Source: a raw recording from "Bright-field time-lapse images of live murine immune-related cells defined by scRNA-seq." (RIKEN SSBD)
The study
The depositors filmed single live mouse cells, then isolated each with an automated cell picker and assigned its type by single-cell RNA sequencing. One set covers three cell lines (T cell, leukemia, hematopoietic progenitor), apparently imaged as a mixture (inferred from the file name); the other covers primary blood CD4+ T, CD8+ T and B cells.

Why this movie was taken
It is one of many single-cell recordings pairing label-free images with a sequencing-defined type. This cell was assigned to the hematopoietic progenitor line. Greyscale bright field, Nikon Ti2-E inverted microscope, 20x objective, one focal plane, 30 frames 1 min apart (0 to 29 min). Brightness is optical contrast and depends on focus; there is no reporter. The field is a 32 x 32 µm crop, enlarged 4x to 0.08 µm per pixel, with fixed contrast and no frames dropped or averaged. The crop appears re-centred on the cell in each frame (inferred), so travel across the dish cannot be read. No treatment or stimulus is recorded; medium, temperature and substrate are unknown. The movie was not chosen for any event.

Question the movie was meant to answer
What do the outline, size and internal texture of this cell look like in bright field, and do they change over 29 min?

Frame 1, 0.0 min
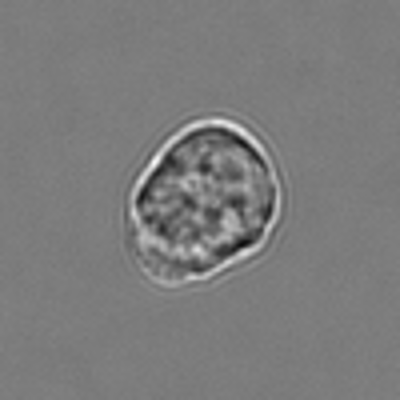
This is a single live mouse hematopoietic progenitor, a blood-forming precursor from a cell line that typically grows in suspension. In such cells a large nucleus usually fills most of the volume, surrounded by a thin layer of cytoplasm packed with mitochondria, vesicles and ribosomes. Beneath the membrane, an actomyosin cortex under tension pulls the cell toward a sphere. Where the cortex weakens or detaches, pressure can push out a bleb; where actin polymerises against the membrane, a pseudopod or ruffle can form. With no stimulus recorded, the movie probes how this cell's shape and interior behave over half an hour.

The cell is already polarised, not round. Its body is about 12 µm across and 13–14 µm along its longer axis, with a smooth, sharply refracting edge around most of it, as expected of a thick, intact cell. At one end it extends a broad, low-contrast lobe a few micrometres wide, with a fainter rim and few coarse granules, so this part is probably thinner and organelle-poor. One frame cannot tell whether it is a bleb or an actin-driven protrusion, or whether it is growing or retracting. The mottled interior probably mixes organelles and chromatin; no nuclear boundary is clear.

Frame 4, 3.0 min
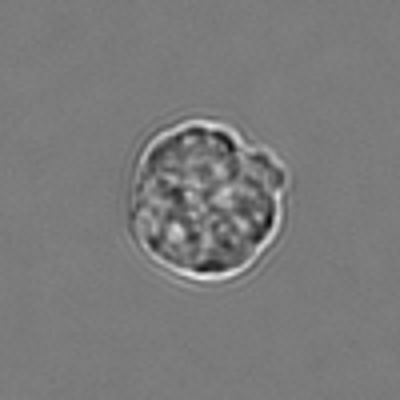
The progenitor keeps remodelling its surface, replacing one protrusion with another within minutes. The broad lobe is no longer recognisable at 1 min, when the cell instead has a rough, scalloped margin on one flank. By 2 min that flank is smoother and the cell is oval, about 11 by 14 µm, with a shallow indentation on its opposite side. At 3 min the body is rounder and bears a new-looking knob about 3 µm wide, set off by a notch.

This pace suits both cortical blebbing, in which blebs in other cells grow in seconds and retract within a minute or two, and actin-driven ruffling. The rough margin leans toward ruffling, while the rounded knob, with a dark line across part of its base, could be a bleb. The cell may also be rolling, since its internal texture reshuffles every minute, so one-minute sampling cannot prove that each protrusion is new. Its body size stays similar, with no sign of sustained swelling or shrinkage.

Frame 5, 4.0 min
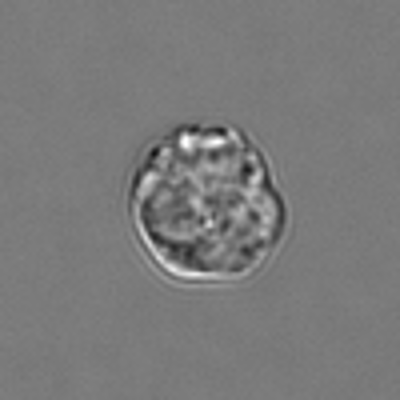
The progenitor has lost the distinct knob within a minute, and its surface is now bumpy around one end. Where the knob and its notch stood, only a shallow dip remains, beside a broader, low bulge. The cell may have pulled the knob back as actomyosin reassembled beneath its membrane, as in bleb retraction elsewhere, or the knob may have spread into this bulge or rolled out of view. The knob's short life fits a bleb but does not exclude a ruffle.

The opposite end keeps a smooth, bright edge, while the bumpy end has a dark rim and two intensely refracting patches just inside it. Since rim contrast reverses with focus, that end probably sits at a different height, so the cell has tilted or reshaped in depth. The patches could be small membrane folds or blebs seen from above, or vesicles. The body remains about 12 µm across, so the cell redistributes its surface without obvious volume change.

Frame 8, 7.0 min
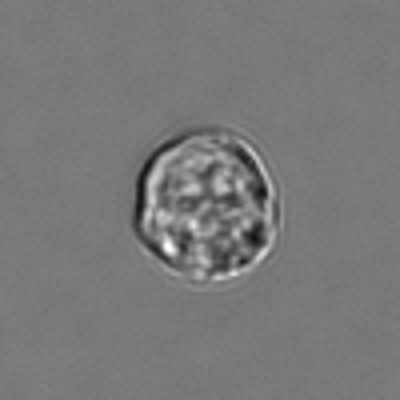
The progenitor has reeled in its larger bumps and become compact, with only slight surface relief. By 5 min the side dip is gone and the bumpy end is smoother, yet that end still carries shrunken refracting patches and the opposite end keeps its smooth, bright rim. Since this polarity held for that minute, the bumps were probably flattened in place rather than rolled out of view, as expected if cortical actomyosin tension pulled in folds or blebs.

By 6 min that polarity is lost: the bright cap has gone, coarse granules fill the interior, and the far end bears a small blunt point. At 7 min the point is no longer distinct and one flank has a low corner. The cell probably turned or tilted between 5 and 6 min, although internal rearrangement or a focus shift could contribute.

The cell now spans about 11 by 12 µm. The slightly smaller outline fits rounding into a thicker shape and does not show volume loss.

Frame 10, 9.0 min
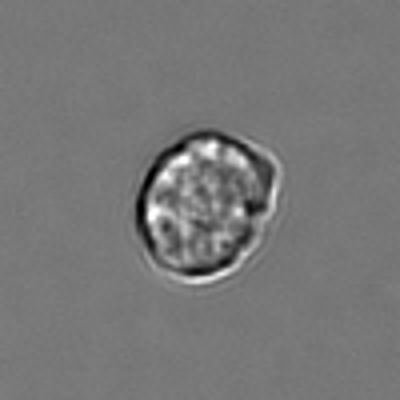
The progenitor pushes out a new, clear protrusion after its brief compact phase, so that rounding was only a pause in its surface activity. At 8 min the cell is slightly broader, with gently scalloped edges and a narrow, granule-poor strip along one flank. By 9 min a blunt cap about 5 µm wide and 1.5 µm high stands on that same side but nearer the opposite end, ending at a notch with a dark spot at its base.

The granular body keeps its rounded contour beneath the cap, whose interior is smooth. This strengthens the bleb reading: membrane probably lifted off the cortex and filled with cytosol while organelles stayed behind. A thin actin-driven ruffle could also exclude organelles. The cap may be the earlier strip shifted along the surface, a separate protrusion, or one rolled into view.

The body's rim is now darker and its granules more peripheral, probably partly because the cell's height or tilt changed. Its overall size remains similar.

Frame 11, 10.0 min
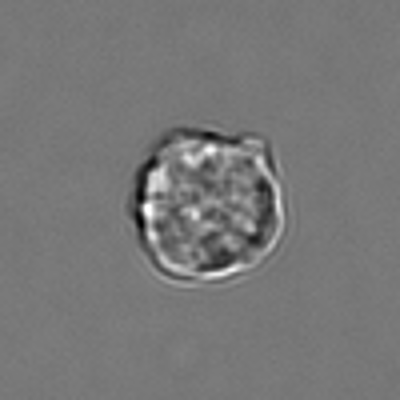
The progenitor has changed its clear cap within a minute: the cap has lost its distinct outline, and its notch has been replaced by a smooth, convex bulge along the same flank. A granule-poor strip about 1.5 µm deep now lies under this bulge, farther along the flank than the cap was, while only a small knob about 2 µm wide stands near the cap's other end.

The opposite flank keeps its dark rim and bright peripheral patches, so a complete roll is unlikely, though a modest turn or tilt remains possible. Probably the cortex reassembled and pulled in part of the cap while cytosol lifted membrane next to it. In other cells, blebs can travel around the edge this way, but an actin-driven ruffle could also shift sideways. The knob may be a remnant of the cap or a new protrusion.

The cell still spans about 12 µm, so it is redistributing its surface without obvious swelling.

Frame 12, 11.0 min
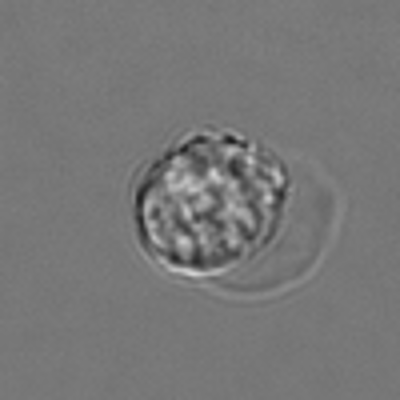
The progenitor has abruptly ballooned: within a minute, a huge clear bubble has swelled from the flank that bulged at 10 min. It spans about 12 µm along the body and projects 4–4.5 µm beyond it. Its thin, smooth edge and nearly medium-like interior suggest membrane lifted away from the cortex over dilute fluid, with the organelles left behind. It may be an unusually large bleb filled with cytosol squeezed from the body; human embryonic stem cells form blebs in about 8 s (PMC6414319), so a minute is ample. Alternatively, an injured membrane may be letting water in, since ballooning also marks lytic death such as secondary necrosis (PMC5216131). One frame cannot decide, and without a permeability dye a leak cannot be shown.

The body argues mildly for a bleb. It has not widened, staying about 11 by 13 µm, whereas general osmotic swelling should enlarge it. Its interior is no more contrasty than at 6 or 9 min, so it gives no clear sign of organelle swelling or chromatin condensation, although its rim is rougher away from the bubble.

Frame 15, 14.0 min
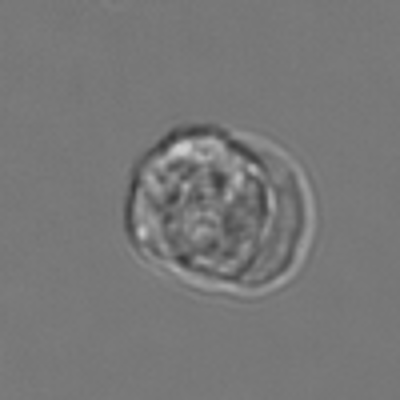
The progenitor's huge bubble is gone from its flank within a minute, which favours a large bleb that the cell could take back over lytic ballooning. By 12 min the cell is a compact oval of about 12 by 13–14 µm, with a dark rim around much of it, a blunt knob about 3 µm wide at one end and a pale fringe about 1 µm deep along the former bubble's flank. In embryonic stem cells, healthy blebs retract in about 20 s and apoptotic ones in about a minute or longer (PMC6414319), so the speed alone does not exclude injury. Rupture could also remove a bubble, but the refractile body and renewed protrusions argue against general lysis.

At 13 min a broad clear cap 2–2.5 µm deep covers a different side, accompanied by a small knob and a granule-poor lobe. By 14 min a cap about 3 µm deep flanks the body on the side where the bubble had been. Its sharp inner boundary may be old cortex that the membrane left behind, with cytosol filling the gap. Probably actomyosin rebuilds beneath each bleb and retracts it while pressure opens another weak site. Rolling could instead carry one clear pocket around, or hide it above or below the body.

The granules fade at 13–14 min, probably because the cell's height or focus changed.

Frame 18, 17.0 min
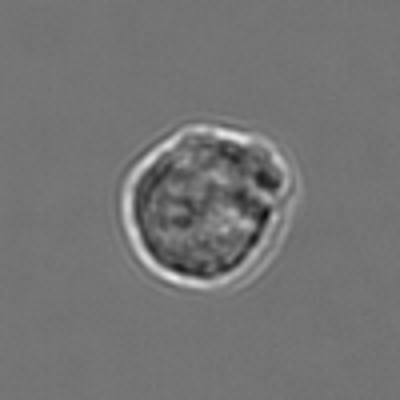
The progenitor takes back its deep clear cap and re-compacts, again without lysing. By 15 min only a strip about 1 µm deep remains on the cap's side, while the opposite flank becomes rough and folded. That crumpled margin could be slack membrane left by bleb retraction or actin-driven ruffles, so both kinds of protrusion may be at work. At 16 min smooth, clear margins 1–2 µm deep flank the granular body on opposite sides, as if membrane has lifted off, or a thin skirt has spread, around much of it. The granules are then at their faintest, with about 60% of their usual contrast, probably because the cell lies at a different height or focus rather than because organelles have gone.

By 17 min most of that margin is gone, leaving a thin fringe beside a notch and a knob about 3 µm wide. The knob looks dark inside, but so did the clear cap at 9 min, so darkness does not show that it holds organelles; it could be a small bleb or cytoplasm squeezed out by local cortical contraction. A dark streak points toward the notch's site at 15 and 16 min, perhaps an early fold. The brighter rim and partly recovered texture probably reflect another change in height or focus.

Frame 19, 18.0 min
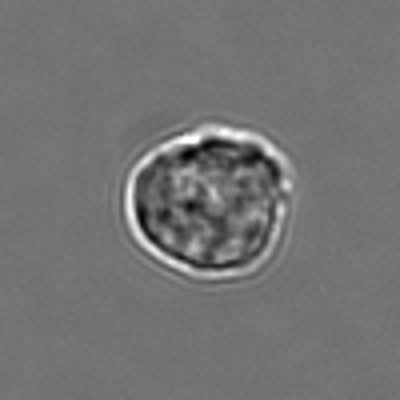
The progenitor has drawn its dark-centred knob back into the body within a minute and become a compact oval, about 12 by 13 µm including its bright rim. At the notch's former site, only a small break in the rim remains, beside a bright bead that may be a last membrane fold. Because this trace stays in place, the knob was probably reabsorbed rather than rolled out of view, as expected if cortical tension retracted a small bleb, or if a local contraction that pinched its base relaxed. This also argues against the knob having been an apoptotic body splitting off, since no fragment lies beside the cell.

The thin fringe along the neighbouring flank has gone too, so its membrane has probably been pulled back onto the cortex. The side next to the knob's site is still slightly uneven, with dark patches beneath its edge that could be folds or displaced organelles. The interior is coarser and more contrasty, but a change in height or focus could explain that.

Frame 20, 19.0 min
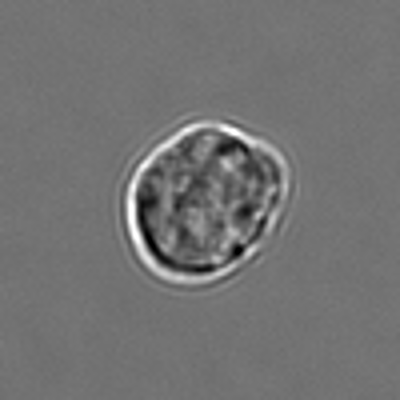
The progenitor's compact phase ends within a minute as it raises a new low bulge about 4 µm wide, over much the same stretch where the dark-centred knob was drawn in. The cortex there may still be weak, although a turn could have brought another stretch to this place. A shallow dip marks one edge of the bulge. Inside it, a faint dark arc continues the body's curve, leaving a strip about 1 µm deep beneath the outer edge. Membrane has probably lifted slightly off its old cortex, making a much shallower bleb than the earlier caps. A low ruffle seen partly from above would look similar.

The break and bead in the rim are gone, so that last fold has probably smoothed out, perhaps giving its slack membrane to the bulge. The flank beyond is flatter, with small bright beads and a dark spot just inside its edge, possibly folds or vesicles. The cell may also have turned, since its interior has reshuffled and the uneven margin seen at 18 min is now mostly smooth. It still measures about 12 by 13–14 µm including the rim, so it is not swelling.

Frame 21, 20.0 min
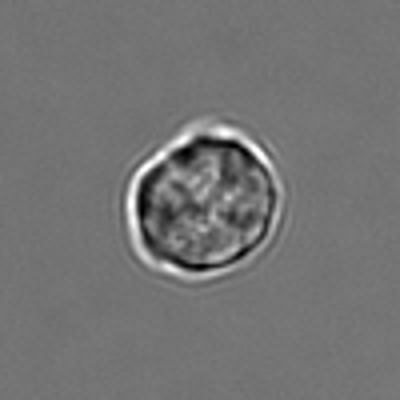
The progenitor flattens its low bulge within a minute and re-compacts, so this bleb or ruffle was as brief as the earlier ones. The dip beside it has gone and the flank now follows one even curve, as expected if actomyosin reassembled under the lifted membrane and drew it back. The small beads and dark spot inside the neighbouring flank have also disappeared, so those folds may have flattened, though a turn of the cell could hide them.

Smoothing is incomplete. A faint, blurred peak about 3 µm wide now rises less than 1 µm from the end next to the former bulge, perhaps a thin new bleb or ruffle lying partly out of focus. A slight dent with a bright bead marks the opposite end.

A dark rim now nearly encircles the cell, fitting a rounder, thicker shape or a small focus change. The cell spans about 12 by 13 µm including its bright rim, so it has kept a similar size and remains intact.

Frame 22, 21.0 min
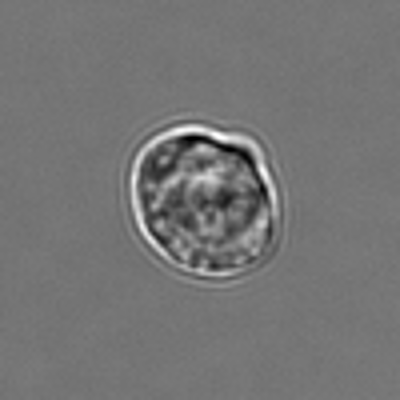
The progenitor breaks its smooth outline again within a minute, raising a blunt shoulder about 4 µm wide beside a shallow dip. The blurred peak at the neighbouring end is gone, so it may have moved along the surface, or one small protrusion retracted as another formed. Relief stays below about 1 µm and the dark inner edge largely follows it, with no deep clear gap, so this is probably a shallow bleb, low ruffle or local cortical contraction.

The flank on the other side of the dip is now fuller and more rounded, and the dent and bead at the opposite end have gone. The dark rim persists mainly along the dipped side, while granules reach the edge at the far end, so the cell has probably tilted. A rounder central zone, partly bounded by a pale arc, could be the nucleus within granular cytoplasm, but focus could mimic it. At about 12 by 13 µm, the cell is not swelling.

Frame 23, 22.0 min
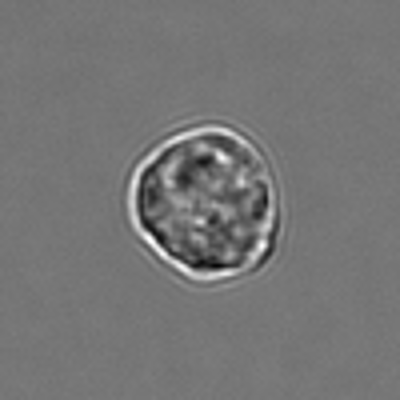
The progenitor loses its shoulder and dip within a minute, and the flank there now follows one even curve. The shallow bleb, ruffle or contraction may have flattened as cortical tension evened out, but it could also have turned out of view. The dark inner rim has switched from the shoulder's side to roughly the opposite flank, and the interior has reshuffled, so the cell has probably rolled or tilted.

Smoothing is again incomplete. The outline is slightly angular, with nearly straight stretches meeting at blunt corners, perhaps where cortical tension is uneven. At the end farthest from the former dip, a low lip about 2–3 µm long has a bright inner band and dark outer edge; it could be a small fold, ruffle or shallow bleb at another height.

The rounder central zone is no longer distinct, which weakens its reading as the nucleus. The cell still spans about 12 by 12–13 µm, so it stays compact and shows no swelling.

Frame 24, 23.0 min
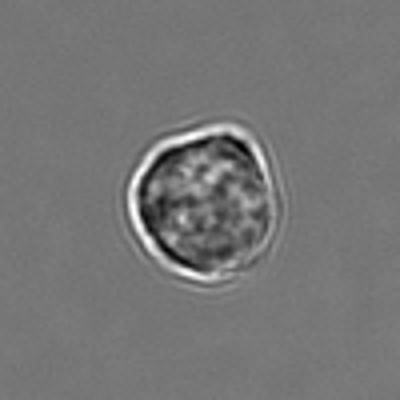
The progenitor bends its surface again within a minute, raising a blunt corner about 4 µm wide beside a nearly straight, slightly hollow stretch. This stretch lies on roughly the side of the 21 min dip, so the same cortical region may have contracted again, although a turn could have brought the old relief back into view. The dark inner edge follows the new contour with no clear gap, favouring cortical bending or a low ruffle over membrane lifting into a bleb.

On the opposite side, the distinct lip is gone, leaving only a thin, broken seam that may be its last fold as the membrane is drawn back. The rim there is now faint and granules reach it, while the dark edge is strong elsewhere, so the cell has probably tilted.

The interior has reshuffled again and its granules look softer, perhaps because they left focus. At about 12 by 13 µm, the cell remains compact and shows no swelling.

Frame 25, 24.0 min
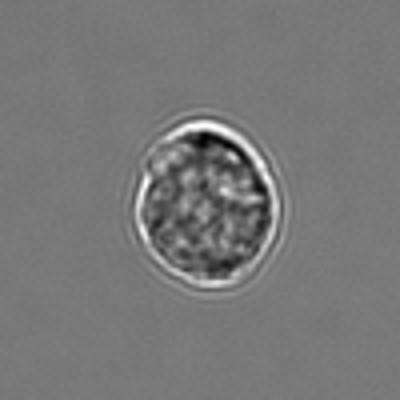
The progenitor rounds off its blunt corner and fills out the hollow stretch beside it, becoming a smooth, slightly tapered oval within a minute. The local contraction proposed there has probably relaxed, letting internal pressure push the cortex outward, though a turn of the cell could give the same profile.

Near the far end of the former hollow, the bright rim now breaks for about 3 µm at a small notch, with pale patches just beneath. This could be a shallow fold, a low ruffle or the start of a bleb, but no clear gap separates membrane from granular cytoplasm. On the opposite side, the broken seam has become a nearly continuous rim, consistent with its last fold flattening.

The strong dark edge now lies mainly along one shoulder, and the granules look sharper, so tilt or focus has probably changed again. The cell measures about 12 by 13–14 µm, slightly longer but marginally narrower, which suggests reshaping rather than swelling.

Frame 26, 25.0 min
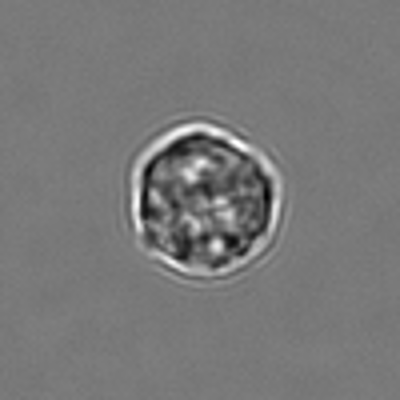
The progenitor shortens from a tapered oval to about 12 by 12 µm within a minute, and its smooth contour becomes angular, with straight stretches meeting at blunt corners much as at 22 min. Cortical tension has probably risen unevenly, flattening some stretches more than others, although an end-on tilt would also shorten the profile. The small loss of outline area therefore does not show volume loss.

The notch and its pale patches have gone without a clear cap growing there, so the suggestion that they were the start of a bleb is not supported; a shallow fold or ruffle fits better. A similar rim break now lies at a corner farther along the same flank, either a new fold or the old one carried round by a turn. Near the opposite corner, a pale sliver less than 1 µm deep separates the dark inner edge from the rim, perhaps slightly lifted membrane.

The dark edge now runs along both flanks and the granules have reshuffled, fitting a thicker, turned cell or changed focus.

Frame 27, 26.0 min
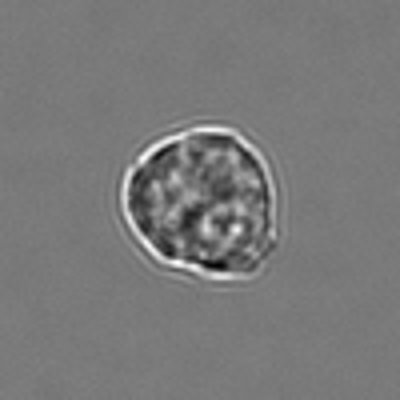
The progenitor pushes its surface out again within a minute, forming a blunt, rough-edged corner about 3 µm wide where the pale sliver of possibly lifted membrane lay at 25 min. The bright rim gives way here to a faint, dark edge with fine parallel streaks just inside. This layering favours a ruffle or folded membrane over the smooth, clear bleb that further lifting would have produced. A small bleb seen at another height remains possible, and the earlier rim break, now gone from its old corner, could also have been carried here by a turn.

Beside the corner, the flank dips slightly over a dark patch, perhaps a local cortical contraction squeezing cytoplasm toward the protrusion. The rest of the cell relaxes its angular shape into a rounded contour with two slight kinks. The interior has reshuffled, so some turning is likely. At about 12–13 µm across, the cell shows no clear swelling.

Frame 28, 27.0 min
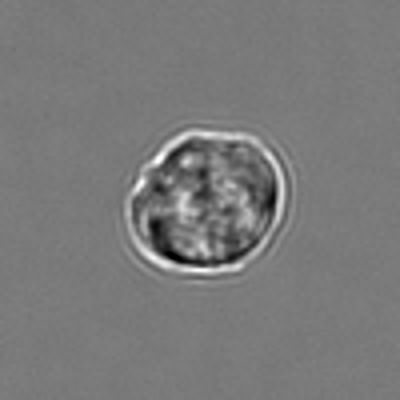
The progenitor takes back its rough corner within a minute and buckles its surface on the opposite flank. Where the corner stood, the rim is bright and continuous, with only a small kink nearby and no streaks or dark dip, so the ruffle or folded membrane has probably flattened onto the cortex.

One of the two slight kinks seen at 26 min lay near the new site, and there the rim now breaks into a shallow notch flanked by bright beads, over about 3 µm. That kink may have deepened as the local cortex contracted and slack membrane folded, although a turn could have brought in a different fold.

Next to the notch, a pale strip up to about 1.5 µm deep separates the rim from a dark inner edge, perhaps membrane lifting into a shallow bleb or a fold at another height. The interior has reshuffled again, so some turning is likely. At about 12 by 13 µm, the cell shows no swelling.

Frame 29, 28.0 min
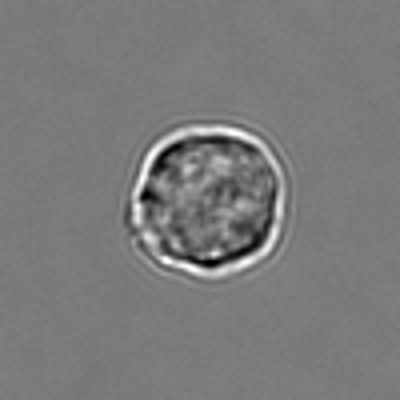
The progenitor smooths out its notch within a minute and roughens the neighbouring stretch of surface, while the rest of the cell rounds up to about 12 by 12 µm. The rim is continuous where the notch was, so that fold has probably opened out. Next to it, where the pale strip lay, the rim is now broken and beaded over about 4 µm, with no clear cap. Membrane there has probably crumpled into small folds or ruffles, so the bleb reading of the strip gains no support, although a quickly retracted bleb could leave similar slack. A turn could also have carried the notch's beads about 5 µm along the edge.

Beyond the rough stretch, the cell forms a low, blunt point between two straightened stretches. The dark inner edge follows it closely, favouring uneven cortical tension over membrane detachment.

The interior looks finer and less contrasty, probably from tilt or focus, and the cell shows no swelling.

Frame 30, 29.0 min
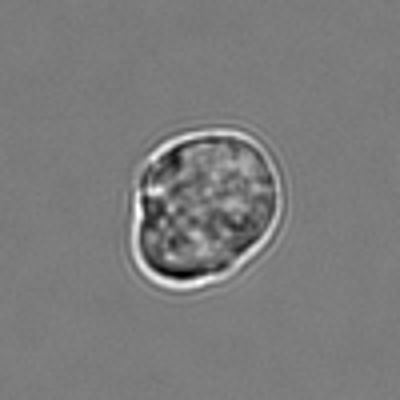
The progenitor ends the movie by bulging again, elongating from about 12 by 12 to 11 by 13–14 µm within a minute. One end forms a broad, rounded lobe about 8 µm wide, set off by a slight dip on each flank. Granules fill it and the dark inner edge follows its contour, so cytoplasm and cortex have probably moved outward together. Uneven cortical contraction at the dips could drive this, rather than membrane lifting into a clear bleb.

The lobe includes the stretch that was crumpled at 28 min, now smooth. A similar break, about 3 µm long with a bright bead inside, lies some 5 µm along the edge. The old folds may have been carried there by a turn, with the blunt point growing into the lobe, or new folds formed as the old ones opened.

The longer but narrower outline suggests reshaping rather than swelling. After 29 min the cell remains refractile and active, supporting the view that its ballooning was reversible.

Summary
The progenitor keeps a fairly constant, organelle-packed body while its surface is continually pushed out and drawn back. In other cells, internal pressure lifts membrane off weak cortex into blebs, actin polymerisation drives ruffles, and actomyosin retracts or flattens both. No molecule was labelled here, so these mechanisms are inferred.

From 0 to 4 min the cell replaces a broad lobe with a scalloped margin, then a knob. It compacts by 6–7 min, then raises a clear cap at 9 min that becomes a neighbouring bulge by 10 min. At 11 min a huge clear bubble projects 4–4.5 µm while the body does not widen. It is gone from that flank by 12 min and the cell stays refractile, so the bubble was probably a reversible bleb rather than lysis. Clear caps return at 13–14 min, clear margins flank the body at 16 min, and a dark-centred knob at 17 min is drawn in by 18 min. From 19 to 28 min the cell makes mostly shallow bulges, folds and corners, then ends with a broad granular lobe at 29 min. Rolling or tilting probably contributed throughout.

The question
The movie answers this partly. The outline is a rounded, uneven oval that changes almost every minute, from lobed (0 min) to compact with a small knob (10 min), ballooned (11 min), low-bulged (19 min), tapered (24 min) and lobed again (29 min). The body mostly spans 11–13 by 12–14 µm. Besides the bubble, clear caps and margins widen the outline to as much as 15 µm at 13–17 min, adding roughly 10–30% to its area; it is back to its usual size by 20 min. The interior is coarsely granular and mottled, without a clear nuclear boundary. Its contrast fades at 13–17 min, to about 60% of usual at 16 min, and then recovers; the rim changes too, so height or focus is the likelier cause.

The texture reshuffles so fully that no turn in the image plane matches one minute to the next, but one focal plane cannot separate organelle movement from tumbling or refocusing. Volume cannot be measured from the outline, and one cell cannot show what is typical of this line.

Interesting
1. The cell made and lost a bubble about as wide as its body within two minutes (10–12 min), and none of three other recorded progenitors shows one like it. This could mean sudden cortical detachment followed by repair, or transient membrane injury. I am confident it left that flank, but only moderately confident it was a bleb that retracted, since a clear pocket could have moved around or behind the body. Imaging every second with membrane and F-actin reporters plus a permeability dye would separate these.

2. Clear caps and margins cluster at 9–16 min, while later relief is mostly shallow or granule-filled. The cortex may have strengthened, or pressure fallen, perhaps after stress from handling or light. My confidence is low with one cell, possible rolling and a focus change over the same period that could alter how well thin membrane shows. Many cells could be filmed in 3D at different light doses, with myosin inhibited or osmolarity changed.

3. The surface hardly keeps its fine relief for a minute. A knob and bulge at 17 and 19 min share a site, but over the whole movie bumps do not favour one place more than chance would give. The cortex may therefore remodel all round rather than at a fixed weak patch, or tumbling may scramble the sites. My confidence is low; a surface-bound bead would track rotation, and a myosin reporter would show whether contraction recurs.

